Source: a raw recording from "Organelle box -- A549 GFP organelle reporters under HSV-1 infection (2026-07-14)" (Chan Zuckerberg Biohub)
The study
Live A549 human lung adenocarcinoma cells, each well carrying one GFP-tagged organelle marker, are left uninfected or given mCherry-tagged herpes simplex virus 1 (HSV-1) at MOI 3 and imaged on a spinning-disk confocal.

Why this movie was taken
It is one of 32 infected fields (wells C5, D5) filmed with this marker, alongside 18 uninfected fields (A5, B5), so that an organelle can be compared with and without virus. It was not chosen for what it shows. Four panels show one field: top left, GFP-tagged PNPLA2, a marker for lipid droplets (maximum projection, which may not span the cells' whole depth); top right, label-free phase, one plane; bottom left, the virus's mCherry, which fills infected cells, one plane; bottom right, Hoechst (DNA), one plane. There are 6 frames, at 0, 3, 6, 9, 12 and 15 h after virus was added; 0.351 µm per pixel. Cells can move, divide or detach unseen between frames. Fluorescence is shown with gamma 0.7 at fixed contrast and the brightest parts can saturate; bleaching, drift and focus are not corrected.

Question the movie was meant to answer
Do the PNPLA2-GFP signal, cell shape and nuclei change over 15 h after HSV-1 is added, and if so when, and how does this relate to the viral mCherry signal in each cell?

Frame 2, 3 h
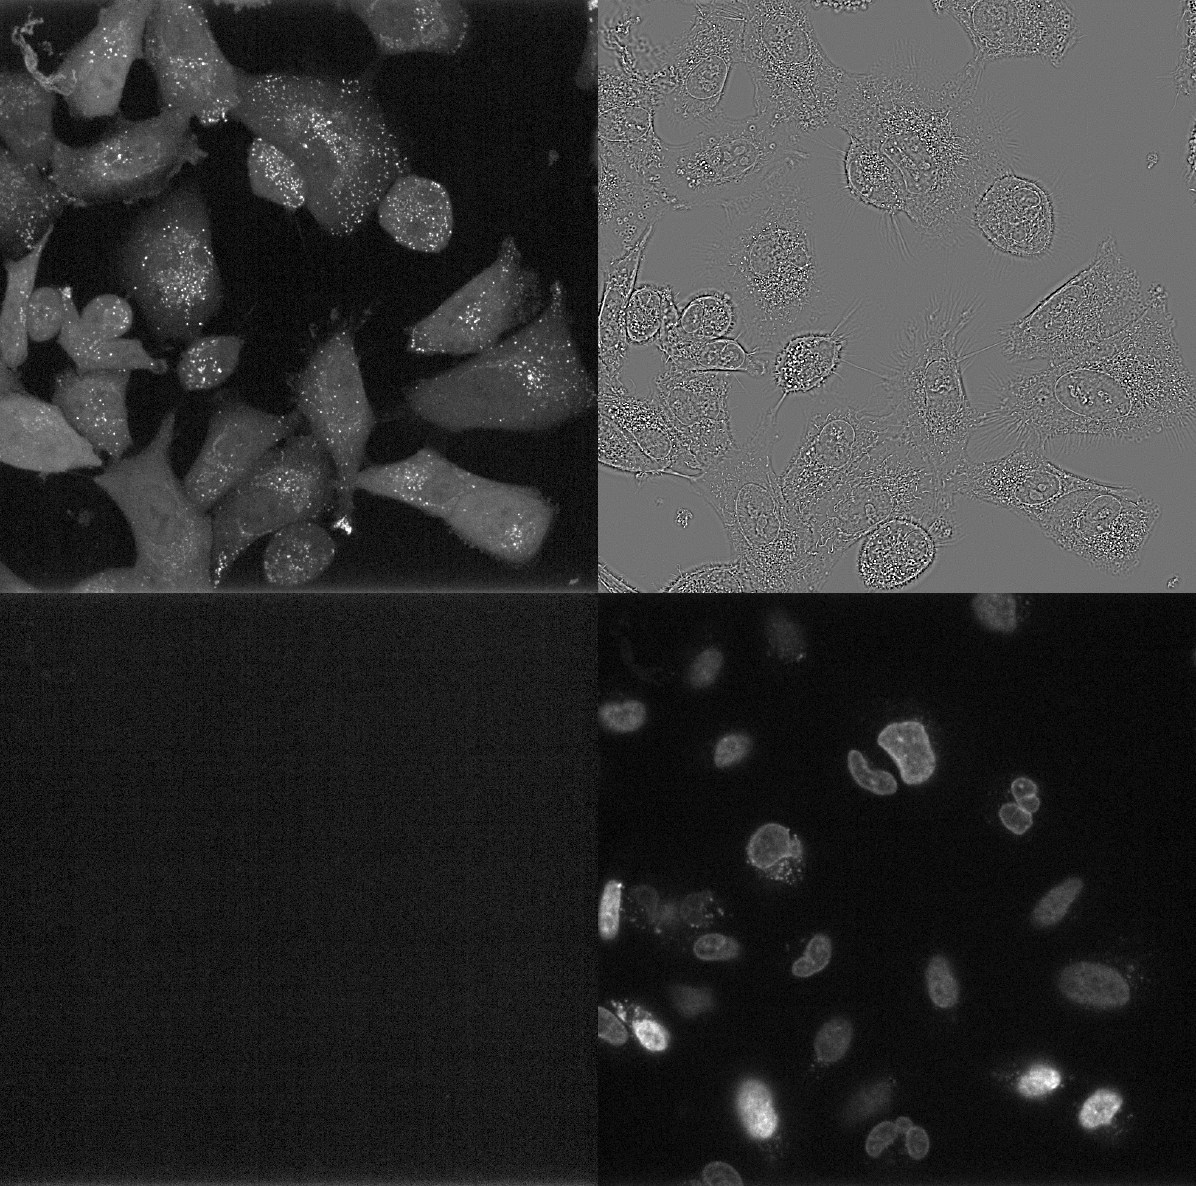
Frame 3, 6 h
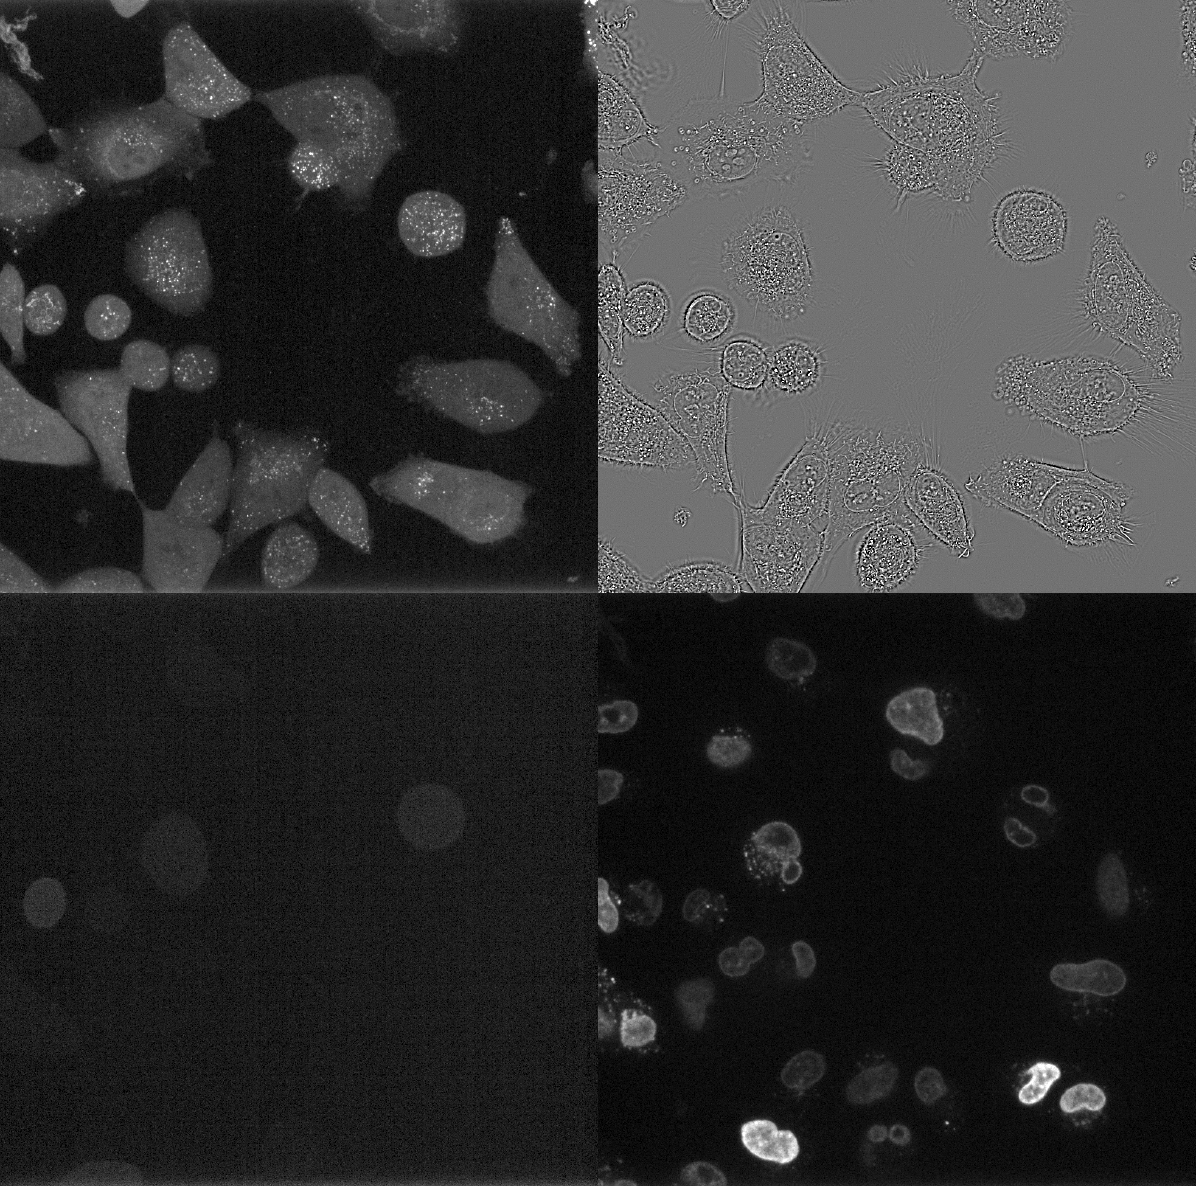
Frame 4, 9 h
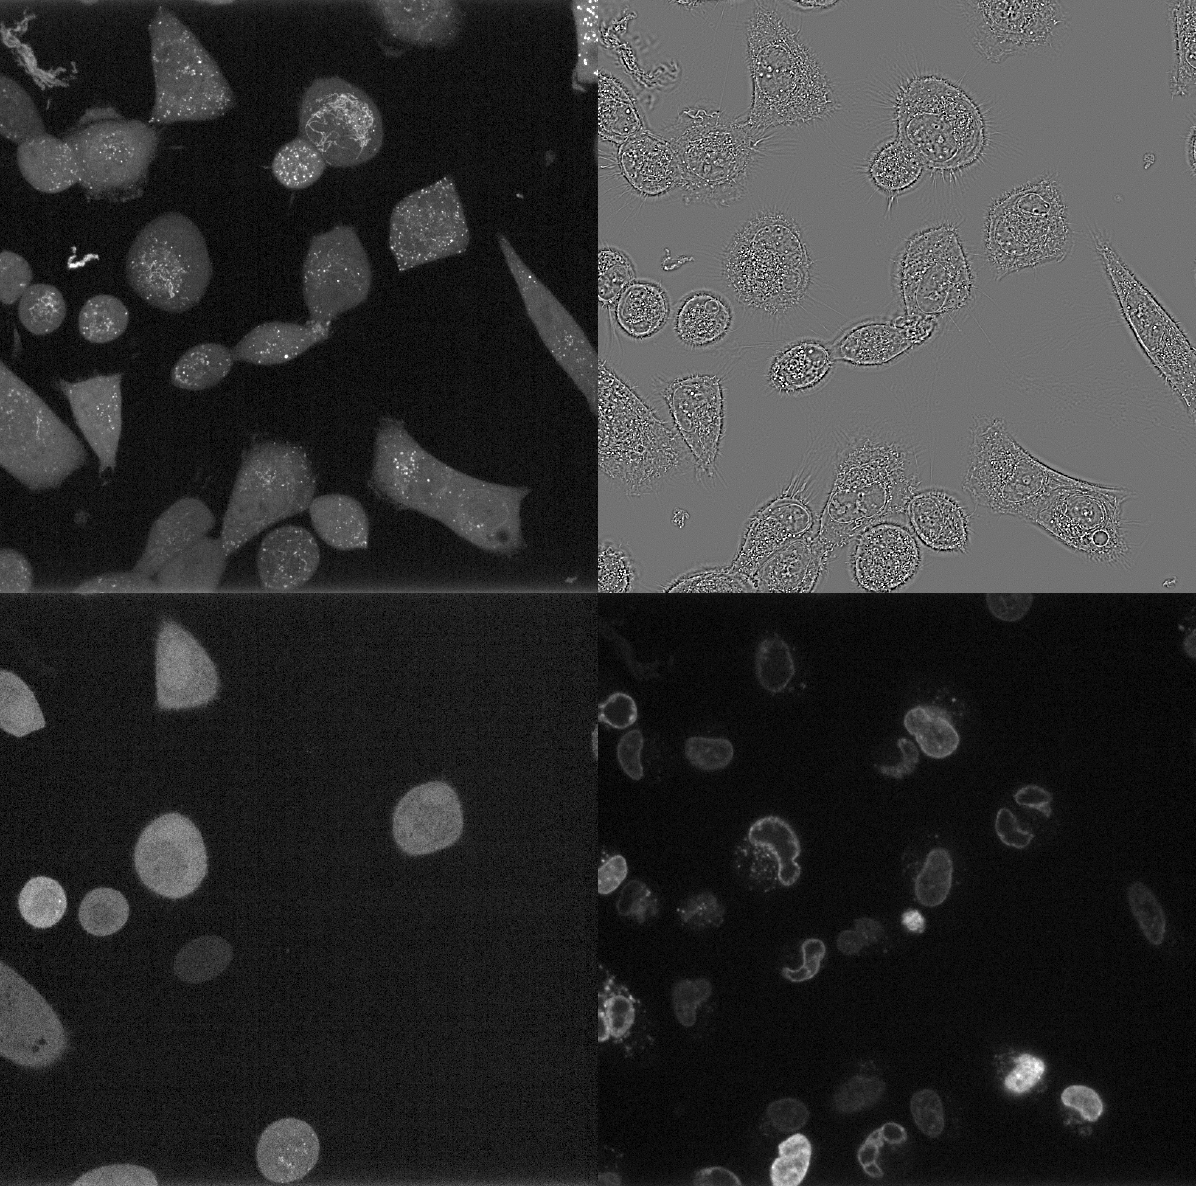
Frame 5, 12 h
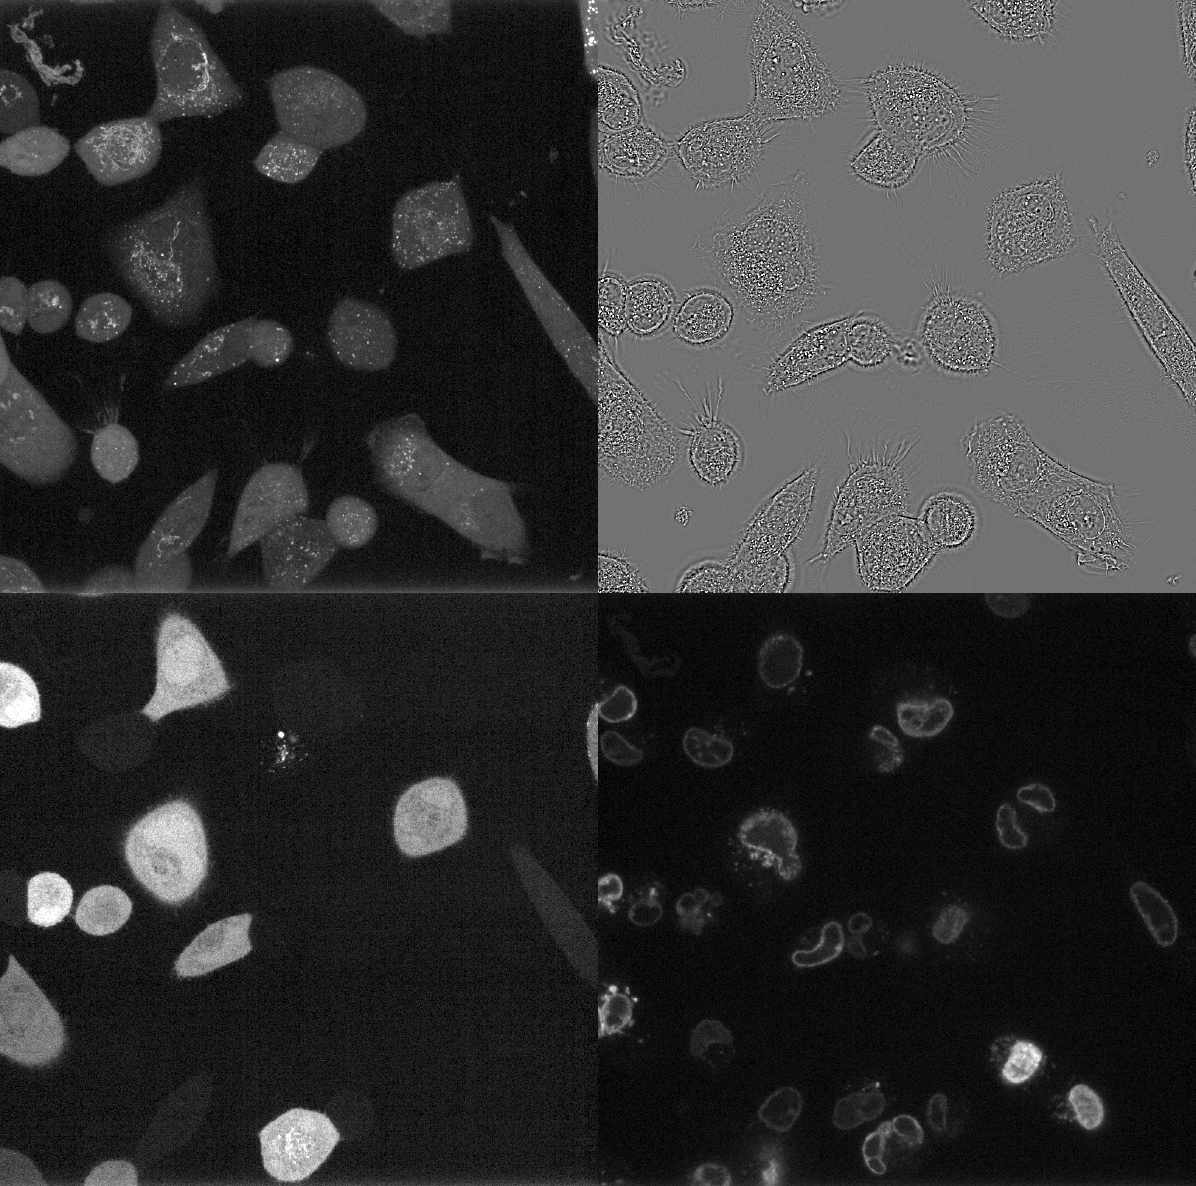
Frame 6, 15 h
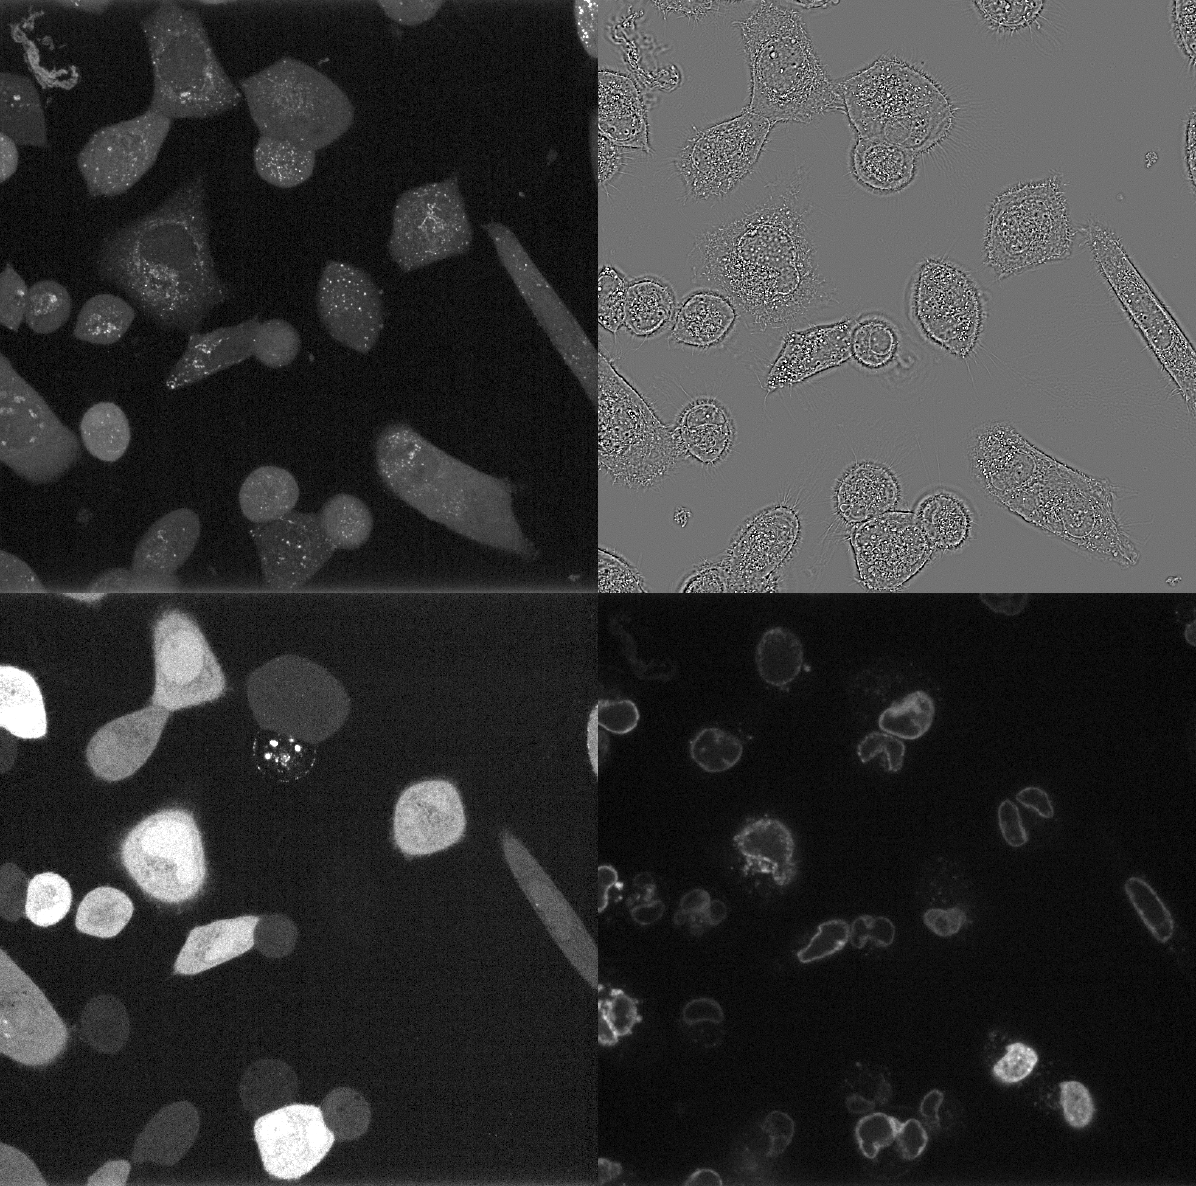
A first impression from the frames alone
Infected-looking cell holds its mCherry in bright bodies and a ring of edge specks, with no cytoplasmic fill. Seen: mCherry fills every other positive cell smoothly. This cell has only discrete granules at 12 h. By 15 h it has several larger, very bright bodies plus fine specks tracing its outline, while its cytoplasm stays near background. Notes: its nucleus is rimmed, as in infected cells, and uninfected cells lack such granules. Inference: the reporter may be made and then aggregated or taken into autophagic or lysosomal compartments, where mCherry resists acid. Alternatively, the cell may have taken up remains of an infected cell, with the edge specks being vesicles, debris or particles bound to its surface. A soluble reporter confined this way is not explained by the background.

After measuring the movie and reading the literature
Virus reporter in bright bodies, often nuclear
In a minority of herpes-infected cells the red virus reporter gathers in bright bodies, more often inside the nucleus than chance would give, which resembles a red-tagged virus shell protein better than swallowed debris, though what the red protein is attached to was not tested.

What cannot be tested here comes first: the movies hold no capsid stain, the construct is not described, and mCherry has no z-stack. What the reporter is attached to is therefore inferred.

What is seen: the cell is real. It has no mCherry to 9 h, granules at 12 h and compact bodies plus a visible ring of specks at 15 h. Between the bodies its signal is 0.062-0.067 against 0.043 background, the lowest of 11 body-containing cells. So the near-absence of fill is 1 of 11, the extreme of a range.

Bright bodies are not unique to it. They occur in 3 of 3 other infected movies and in 0 of 2 uninfected ones. A rough classifier finds at least two foci in 16 of 74 segmented infected regions at 15 h.

Where the bodies lie separates the explanations. With hand-drawn outlines, 38 of 53 bodies in 11 cells are inside the nucleus, against 22.7 expected by chance, and 10 of 11 cells have at least one. Against this, 15 bodies are outside, one cell has 0 of 4, and the target alone (4 of 6, nucleus 44% of its area) decides nothing. The outlines were not blinded and bodies in one cell are not independent. The earlier automatic masks gave weaker figures.

The ring is weaker than it looks: 13 of 27 specks lie at the target's edge against 34% of its area (p 0.09), and 0 of 4 other cells show enrichment. I keep it only as something seen in one cell.

Nuclear excess argues against lysosomes or swallowed debris as the main cause, though either may supply some extranuclear granules. It fits a reporter joined to a structural protein: tagged VP26 forms nuclear aggregates in HSV-1 (PMC3432071; PMC4664988). Most cells are nevertheless smoothly filled, which needs free mCherry as well, perhaps from a mixed stock; fluorescent fusions are known to select for reversions. That is a guess.

Could processing make the pattern? mCherry is a single slice, so projection did not create it; the GFP projection was used only for cell outlines in the edge test. Background lies above black, so weak fill was not clipped. Saturation and gamma enlarge the bodies, and reduction in size blurs them, so their sizes are upper bounds. A body just above or below a nucleus could be counted as inside.

What is left as new is only the coexistence of bodies and smooth fill in this infection. For the movie's question, mCherry brightness may not be one scale of infection across cells. Sequencing the construct, plaque purification and a VP5 stain in z-stacks would decide.

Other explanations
1) Autophagic or lysosomal mCherry (about 10%): fits juxtanuclear granules, the 15 of 53 extranuclear bodies and mCherry's acid resistance; does not fit bodies inside Hoechst rims. 2) Uptake of infected-cell debris (about 5%): fits edge specks in the target; does not fit nuclear bodies in 10 of 11 cells. 3) Free mCherry aggregating in nuclei or with other viral structures (about 15%): fits nuclear bodies in filled cells; harder for the target with almost no fill. 4) Another fusion, such as tegument: not excluded; a membrane glycoprotein fits poorly with nuclear bodies. 5) Autofluorescence or bleed-through: 0 spots in 14 uninfected frames; correlations with GFP 0.20-0.24 and Hoechst 0.16-0.21 in the target. 6) Fill outside the imaged plane: the plane cuts the target's nucleus and edge and shows the neighbour's fill, so unlikely; no mCherry z-stack exists to test it. 7) Bodies above or below the nucleus in the same optical slice: a confocal slice makes this less likely but cannot exclude it per body.

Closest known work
Nearest: PMC3432071 (opened in passages): fluorescent VP26 in HSV-1 forms nuclear aggregates depending on tag, cell type and stage. Same: nuclear bodies in HSV-1-infected cells. Differs: tags named in the passages are CFP, GFP, YFP and mRFP; no filled-versus-punctate mixture seen there. Left as new: only that bodies and smooth fill coexist in one mCherry HSV-1 infection of A549 cells. PMC4664988 (opened in passages): review; assemblons as dead-end capsid-protein aggregates, and fusions selecting for reversions, deletions and compensatory mutations. PMC5977239 (opened in passages): HSV-2 VP26-mNeonGreen with nuclear, cytoplasmic-punctate and membrane-associated fluorescence and occasional whole-cell fluorescence; no aggregates; says earlier fusions reverted to non-fluorescent virus. PMC9241892 (opened in passages): mRFP-VP26 HSV-1; excluded cells with extensive fluorescence aggregation. PMC7948757 and PMC11311385 (abstracts only): dual-reporter staging; xenophagy.

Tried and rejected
Edge-speck enrichment was tested in 5 cells and did not reach significance in any, so the claim of particles at the surface is dropped as general. The fixed-threshold spot detector counts edges and grain in infected frames and is used only for controls. The per-cell classifier gave at least 2 foci in 2/22, 5/17, 4/16 and 5/19 segmented regions at 15 h, that is 16 of 74; it merges touching cells, misses foci in 3 saturated cells and missed the target at 12 h. First automatic nuclear mask replaced by hand outlines after failing in C5_12 frame 3 (0 of 7 spots, mask 4% of cell) and inflating the target; in that run bright spots inside the mask were also only 11 of 25, 19 of 38 and 10 of 22 in three cells with granular fill. Registration shifts (5,1) and (1,3) px, correlations 0.53-0.60. Two cells with only fine granules (D5_11, 371,215 with no resolvable nucleus, and 368,322) were viewed but left out of the 11.

